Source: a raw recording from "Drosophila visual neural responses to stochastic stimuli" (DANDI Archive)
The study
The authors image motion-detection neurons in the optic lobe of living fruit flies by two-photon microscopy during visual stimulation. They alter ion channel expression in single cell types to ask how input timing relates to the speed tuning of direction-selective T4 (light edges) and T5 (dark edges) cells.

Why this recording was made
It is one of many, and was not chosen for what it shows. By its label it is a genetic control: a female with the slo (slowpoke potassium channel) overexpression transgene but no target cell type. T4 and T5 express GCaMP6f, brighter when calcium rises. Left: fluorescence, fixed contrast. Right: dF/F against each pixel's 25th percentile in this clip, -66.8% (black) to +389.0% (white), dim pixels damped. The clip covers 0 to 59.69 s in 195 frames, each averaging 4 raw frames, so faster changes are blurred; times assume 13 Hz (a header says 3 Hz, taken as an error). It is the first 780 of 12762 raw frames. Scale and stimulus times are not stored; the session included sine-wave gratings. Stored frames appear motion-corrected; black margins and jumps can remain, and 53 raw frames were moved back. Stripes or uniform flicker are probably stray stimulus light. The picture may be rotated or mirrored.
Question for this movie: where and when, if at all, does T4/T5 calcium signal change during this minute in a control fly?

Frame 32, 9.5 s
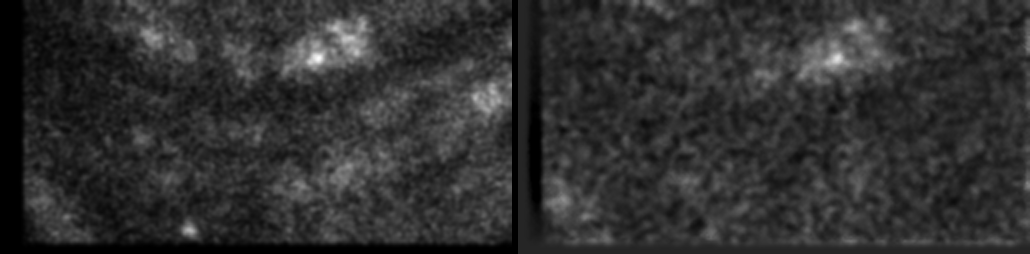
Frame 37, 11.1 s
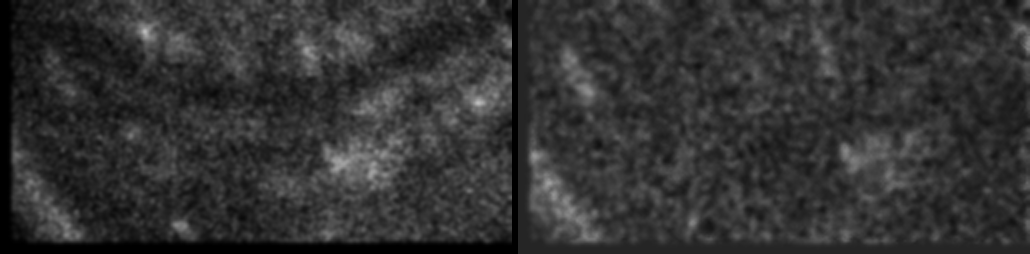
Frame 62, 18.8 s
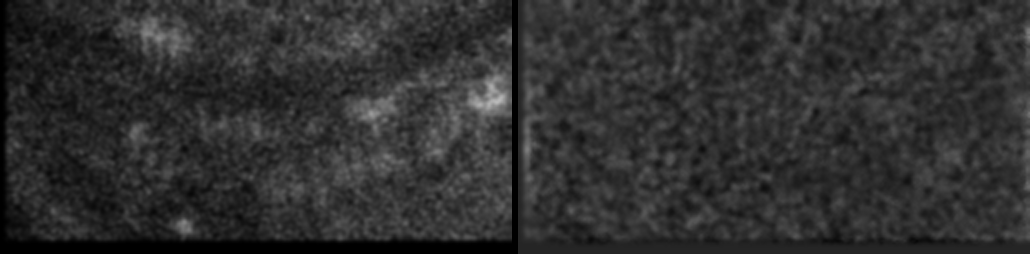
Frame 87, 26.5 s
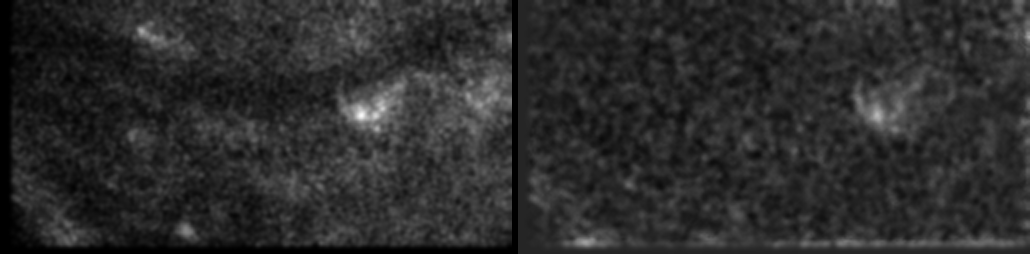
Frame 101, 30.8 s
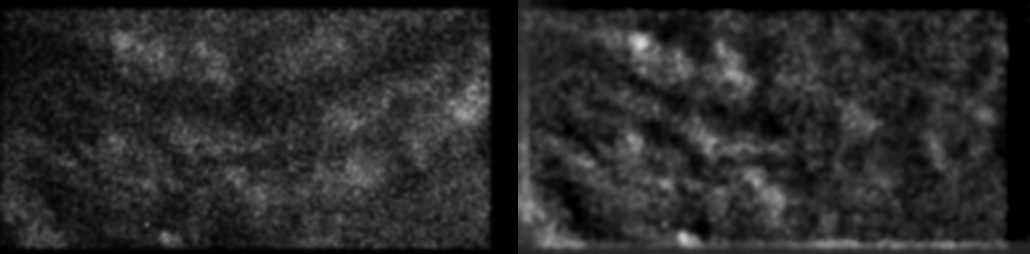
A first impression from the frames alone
One upper-band site takes part in all five main bouts despite opposite sweep directions and presumed polarities. Seen: roughly the same site is raised at 9.5-10.2, 25.2-25.5, 32.9-34.2, 46.5-48.3 and 57.8-59.7 s. It is by far strongest in the third and fifth bouts, whose sweeps run in opposite directions, and weaker at 25 and 47 s. Known: each lobula plate layer carries terminals tuned to one direction, from both T4 and T5. Inference: mixed polarity at a site is expected, but strong responses to both senses of sweep are not, if this is one layer and the apparent sense matches stimulus direction. The optical section may mix layers, the band may not be a single layer, or the third and fifth stimuli may differ along another axis.

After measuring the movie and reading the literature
One patch joins five bouts; opposite directions unproven
In one control fly, a patch of motion-sensing nerve-cell branches brightened in all five bursts of this minute, but without a record of the stimuli, and with each burst seen once, it cannot be shown that the patch answers opposite directions of motion.

The decisive test cannot be run: the stimulus record is missing and each bout occurs once. Whether this patch answers opposite directions is therefore untested.

T4 and T5 terminals in each lobula plate layer prefer one direction (reviewed), so a patch answering both senses strongly would need explaining.

What is seen, in one fly, is a patch that brightens in five of five bouts, with dF/F peaks of 1.03, 0.47, 2.49, 0.95 and 2.18 over quiet noise of 0.03. The two largest are clipped in up to a fifth of pixels. Bout timing is shared by five of six flies, all ten pairs exceeding every circular shift; the Mi1-slo fly does not share it. The activity is therefore probably driven by a common stimulus sequence.

The patch is not uniform. Bouts 1 and 5 weight its left and centre, bouts 2 and 4 its right corner, but these are differences of emphasis: most of bouts 2 and 4 overlap bout 5. Position in the visual field could explain them as well as direction tuning could.

For bouts 3 and 5, the pair in question, the footprints nearly coincide (Jaccard 0.93), and only 1.4% of 1965 unclipped pixels clearly prefer one. This counts against separable subregions, the first reader's suggested refutation, though mixing finer than the image resolves remains open.

The opposite sweep is weak. Bout 5 crosses the patch left to right over 3.6 displayed frames; bout 3 lights it within 1.1, near the sampling limit, with a shallow reversed x gradient. That sign survives changes of threshold and removal of clipped pixels. Over the whole upper band, however, the orders are uncorrelated (r -0.02), and in the lower band they agree. A different axis or speed fits better than a reversal, but a faster reversed stimulus is not excluded. Averaging four raw frames limits this comparison, and the bout 3 rise falls in displaced frames, although its pattern persists after the image returns (r 0.88).

No movie of six shows bouts 3 and 5 reversed beyond a map-shift null; another bout pair passes in one of six, as expected by chance. That null is wide, so this is weak evidence.

I conclude that the two stimuli share a direction component of this patch, or that several subtypes share its pixels; the data do not choose. The nearest paper opened found overlapping response areas for stimuli sharing a component and rarely otherwise; varied tuning within layers is also in print. The source paper could not be opened, only its abstract. Nothing new is established.

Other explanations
1. Shared preferred-direction component, about 48%, and 2. several subtypes within pixels, including a dendritic layer where subtypes intermingle, about 40%: evidence for and against as above. For the dendritic version: T4/T5 dendrites lie in the medulla and lobula. Against: nothing in the movie identifies the band.
3. Motion or focus change making or altering bout 3: 5%. For: its whole rise falls in displaced frames, and averaging 4 raw frames with a 1.1-frame spread could hide or distort a sweep. Against: the map at 107-109 matches that after return at 110-112 (r 0.88), and other flies respond at 32-36 s.
4. Terminals of one subtype answering both opposite directions: 4%. For: same footprint, reversed local x gradient. Against: strong direction selectivity in print; no reversal over the band.
5. Spontaneous or state-driven: 3%. Against: timing shared by 5 of 6 flies.

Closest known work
Nearest: PMC5047565 (opened). T4/T5 terminal areas activated by one diagonal direction overlap those of its two component directions (34.8% and 48.1%) and rarely the other two (3.0-5.6%). Same: one area answering more than one stimulus. Differs: stimuli known. It favours a shared component here and speaks against opposite stimuli sharing an area. Left as new: nothing established.
PMC8769539 (opened): T4/T5 terminals, GCaMP6f, ON and OFF edges in eight directions; six subtypes, varied tuning within layers, opposite tuning in adjacent layers. Differs: single terminals and known stimuli.
PMC5582866 (opened): one cardinal direction per layer, dendrites in medulla and lobula; supplies the expectation.
PMC10522332 (opened): same lab's region selection. PMC5737883 (opened): uses a single-subtype driver to image T4c/T5c dendrites.

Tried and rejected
- Non-overlapping subregions for bouts 3 and 5: came out against (1.4% of unclipped pixels).
- Reversed onset order between the 24-27 s and 32-36 s bouts as a general pattern: raw r was negative in main and three others (-0.40 to -0.69), but against shifted maps only 1 of 6 passed p<0.05 (p 0.031), with main at p 0.18. Dropped.
- Bout 3 as the sum of bouts 1 and 2: R2 0.63.
- Clipping as the cause of the reversed local gradient in bout 3: sign stays with clipped pixels removed.
- Block counts at a fixed threshold: not used; false positives in quiet frames 3-55%.
- The map-shift null is wide (about +/-0.4 to 0.8), so it has little power for any single movie.

